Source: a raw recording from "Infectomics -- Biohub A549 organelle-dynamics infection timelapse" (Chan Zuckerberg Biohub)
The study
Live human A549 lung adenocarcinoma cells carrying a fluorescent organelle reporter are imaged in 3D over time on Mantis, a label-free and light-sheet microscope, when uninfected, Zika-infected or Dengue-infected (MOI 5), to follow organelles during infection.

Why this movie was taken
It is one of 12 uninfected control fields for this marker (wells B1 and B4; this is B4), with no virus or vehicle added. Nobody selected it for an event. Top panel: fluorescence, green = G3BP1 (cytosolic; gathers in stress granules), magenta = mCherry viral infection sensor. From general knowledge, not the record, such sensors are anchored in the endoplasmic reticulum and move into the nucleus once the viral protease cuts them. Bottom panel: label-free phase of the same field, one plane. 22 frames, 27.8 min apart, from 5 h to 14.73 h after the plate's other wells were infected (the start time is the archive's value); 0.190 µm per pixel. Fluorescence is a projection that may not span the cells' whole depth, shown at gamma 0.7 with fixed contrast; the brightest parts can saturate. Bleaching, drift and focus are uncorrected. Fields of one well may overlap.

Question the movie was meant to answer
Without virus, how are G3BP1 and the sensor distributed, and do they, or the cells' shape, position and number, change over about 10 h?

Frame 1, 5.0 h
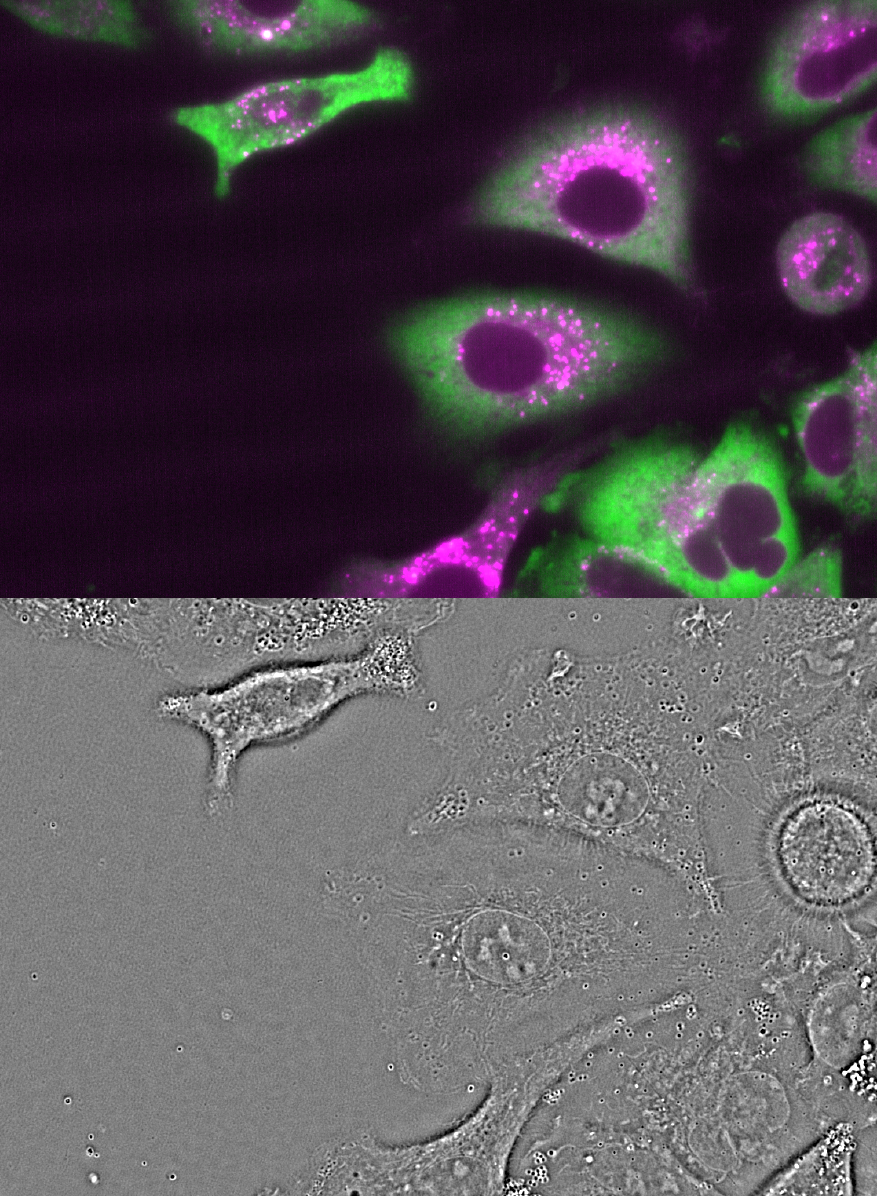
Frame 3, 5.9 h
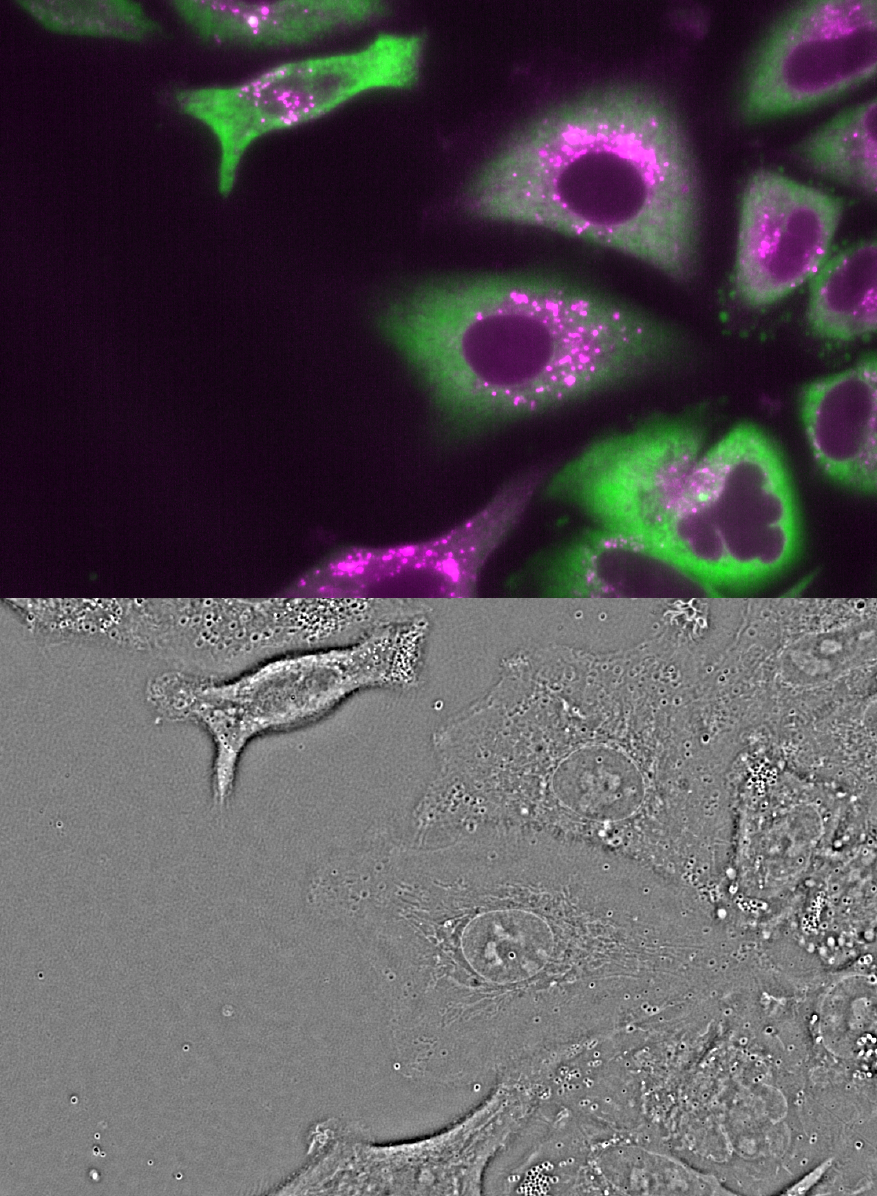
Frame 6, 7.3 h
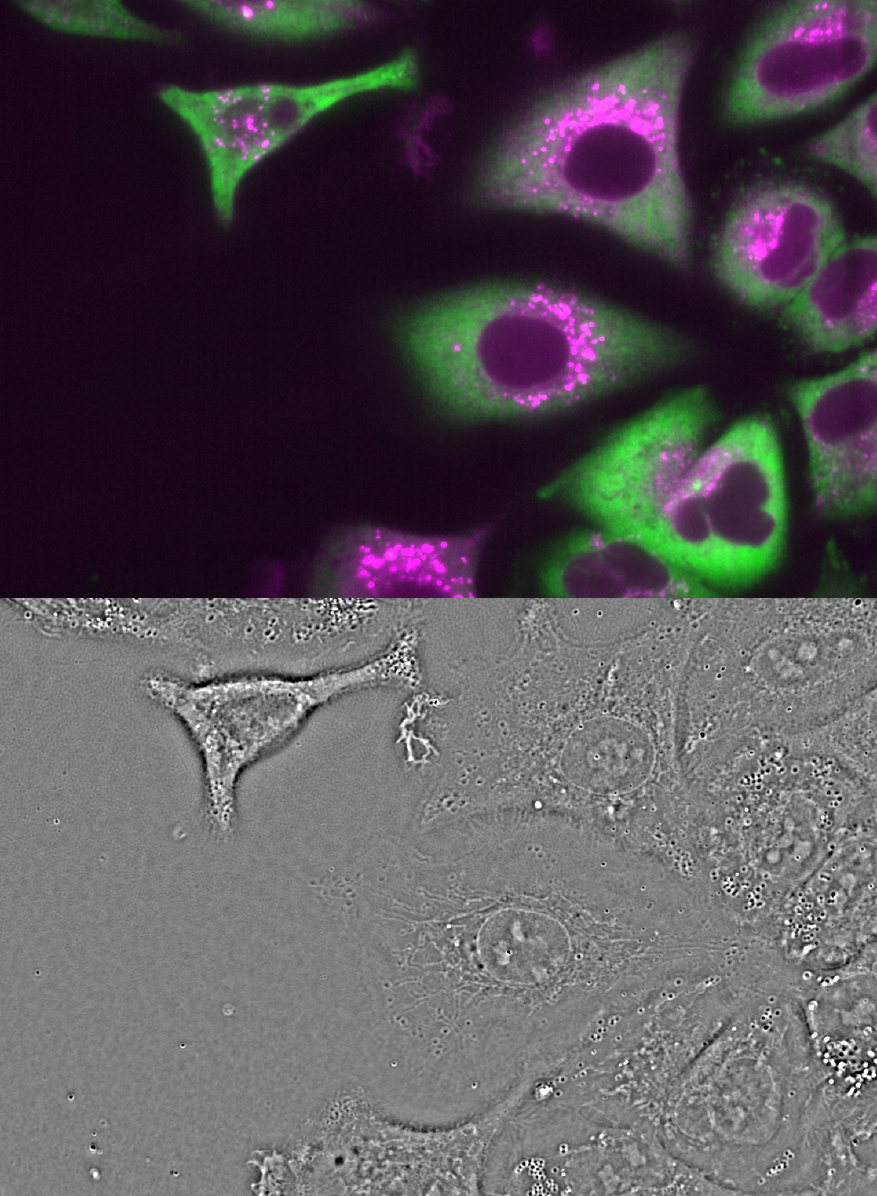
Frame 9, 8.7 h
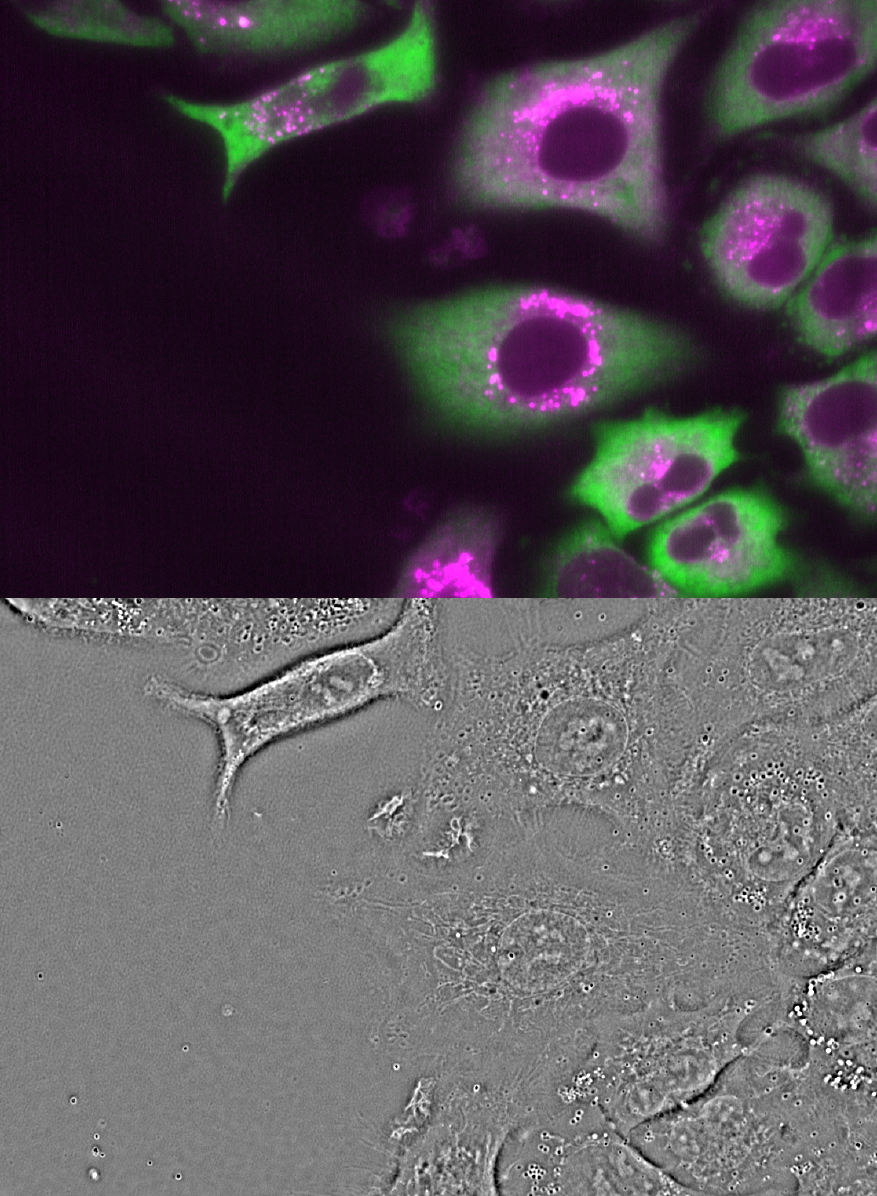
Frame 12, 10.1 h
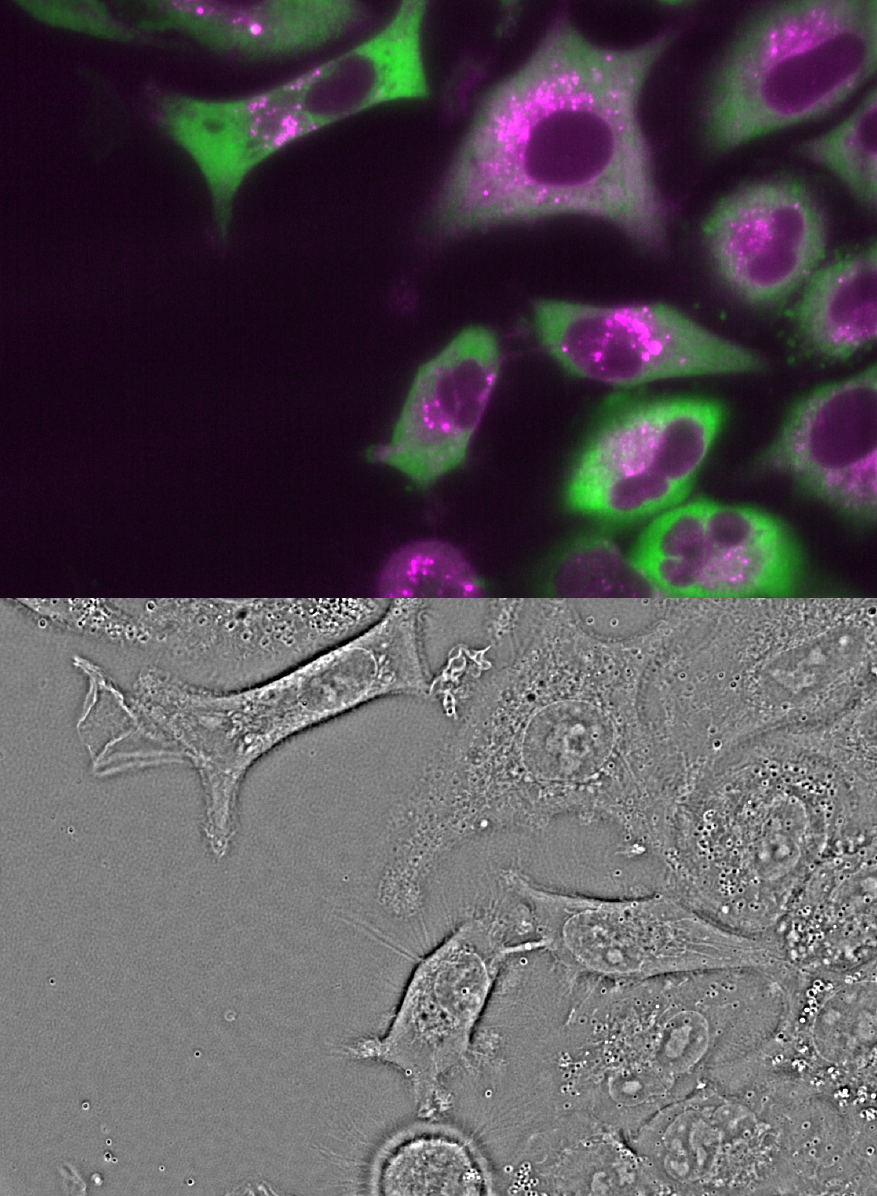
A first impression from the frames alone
A single juxtanuclear G3BP1 spot is lost at mitosis and reappears, one per cell, in both daughters. Frames: one compact G3BP1 spot persists next to the lobed nucleus from 5.0 to 7.8 h. It is absent in the rounded cell at 8.2 h and not distinguishable at 8.7 h. It is seen again in one daughter from about 10.6 h and in the other, fainter, by 12.9 h. It lies in the sensor-rich zone beside the nucleus but holds no extra sensor. No other clearly followed cell shows one. Known: stress granules normally appear as many scattered granules, and many condensates dissolve in mitosis. Inference: this could be a pericentrosomal G3BP1 body, a condensate that re-forms in the same place, or an aggregate leaving and re-entering focus. No spot is seen at either side of the plate at 8.2 h, which argues weakly against simple centrosome binding. The cell expresses G3BP1 strongly, so overexpression may be the cause.

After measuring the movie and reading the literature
G3BP1 spot lost at division, later regained
In one dividing human lung cancer cell with no virus, a single dot of the stress-granule protein G3BP1 beside the nucleus could no longer be seen at division, and a dot became clear in each daughter about two to six hours later, though it may partly have moved out of the imaged depth.

The decisive test, the raw z-stacks, was not available, so what follows concerns a projection that may be thin.

G3BP1 is a cytoplasmic protein best known for gathering into many scattered stress granules. In this uninfected field one lobed-nucleus cell instead holds a single compact G3BP1 spot beside its nucleus, 9-16 SD above its cytoplasmic texture in all seven frames before division, with no extra sensor. At metaphase nothing stands out (z 3.9 against 3.6); even half of the earlier spot, pasted in plane, would have been seen. Both daughters later show a spot, clear at 2.3 h and 5.6 h after metaphase. The observation is confirmed as seen, in one complete lineage.

Other fields supply parts of the sequence, in 2 of 5 movies. In sensor-free well B1 a binucleate cell has a flickering spot for most of the film, then none clear through division; its prophase frame holds two weak peaks, and its daughters, followed for only about an hour, show none. A dim pair there each gain a spot. In a dengue well one of two daughters gains one, which fades again. In sum, 2 of 2 spot-bearing cells lost the visible spot, none of 4 mitotic cells measured had a clear one, and 5 of 8 daughters gained one. These lineages were chosen, and other divisions were not measured. A very bright cell in B1_000000 divides with no clear spot before or after. Expression level alone therefore looks insufficient, but was not tested quantitatively.

I favour a G3BP1 body near the cell centre that disperses at mitosis and re-gathers in daughters (0.6). Its place at the centrosome, its condensate nature and the merging of puncta are inferred. Could the projection have produced this? Yes, in part: mitotic cells are tall, the spot flickers in interphase, and one daughter's spot disappears in the last frame as the field looks defocused. I give that rival 0.33. Against it are the repeated loss and the hours without a clear spot in flattened daughters. An aggregate caused by the tag also remains open.

There is no source paper, and the record does not mention the spot. The nearest papers opened are reviews: most condensates dissolve at mitotic entry, with DYRK3 inhibition giving mixed stress-granule/pericentriolar bodies (PMC9321858), and centriolar satellites vanish in mitosis and return in interphase (PMC8650133). The cycle is of a known kind; what remains new, after nine limited searches, is a single G3BP1 spot following it. Next: z-stacks, then antibody against untagged G3BP1 with gamma-tubulin, PCM1 and poly(A) RNA.

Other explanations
1. Out of the projected depth (0.33). For: the rounded cell is about 21 µm across with a crisp plate, suggesting a thin slab; daughter 1's spot is lost at frame 22 as the field defocuses; cell A's and the C4 daughter's spots flicker. Against: loss in 2 of 2 cells; no clear spot for about 2-6 h after metaphase in daughters that had already flattened; return as weak puncta (by eye). Not excluded.
2. Tag or overexpression aggregate, or aggresome (0.2; concerns what the body is and overlaps with the explanation). For: the brightest spots are in bright cells; weak puncta near the nucleus merging is aggresome-like. Against: spots also occur in cells that look dim, and a very bright cell has none; but spot frequency against G3BP1 level was not measured, ring brightness is not whole-cell expression, and the high ratios of the dim pair rest on a small denominator (0.06-0.09). An inert aggregate should pass to one daughter.
3. Ordinary stress granules, including light stress (0.1). Against: one spot per cell for hours at one site; scattered granules at C4 frame 22 look different.
4. Autofluorescence or bleed-through (0.05). Against: the mother's spot has no matching sensor signal (0.76-1.12), and similar spots occur where the sensor is lacking. For: red-channel ratios were raised in single frames (1.31 daughter 1, 1.84-2.14 cell A, 1.64 the dim pair), the latter in a near-empty red channel.
5. Stable binding to centrosomes through mitosis: no pole spots at metaphase argues against it, subject to depth.

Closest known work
Nearest opened: PMC9321858 (passages), a review citing Rai et al. 2018: most condensates dissolve at mitotic entry; DYRK3 inhibition yields aberrant mitotic bodies with stress-granule, speckle and pericentriolar components. Same: stress-granule material is kept dispersed in mitosis. Left as new: a single interphase G3BP1 spot in unstressed cells, followed live through one division and regained by both daughters.
PMC8650133 (opened, passages), review: centriolar satellites disappear in mitosis and reappear in interphase. Same timing and probably same region. Differs: PCM1, not G3BP1.
PMC6627235 (opened, passages), satellite proteome: satellites dispersed in mitosis by DYRK3. A search of its text for G3BP or stress granule returned no passage naming either; its data tables were not checked.
PMC12216156 (abstract only): reversible G3BP1/2 condensates in beta cells; glucose-controlled, not tied to division.
Rai et al. 2018 itself was not opened.

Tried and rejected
In-plane detection failure in the mitotic cell: rejected for a spot of half strength or more by injection in 2 mitotic cells, 3 images; a quarter-strength spot would often be missed (40-82% above the real maximum for the mother's spot). 'Only this cell': rejected. Sensor bleed-through: rejected for the mother only. 'Overexpression alone': weakened, not rejected; frequency against G3BP1 level was not measured. Automatic puncta counting during return: did not resolve the puncta seen by eye, so coalescence is not measured. The first unrestricted peak search picked cell edges and was replaced. Some windows for the dim pair fell on a neighbour or the frame edge (pair0 frames 10, 15-17); those values are not relied on. Not done: prevalence over all cells, all divisions in all fields, z-stacks. No tool calls were left for further tests at revision.

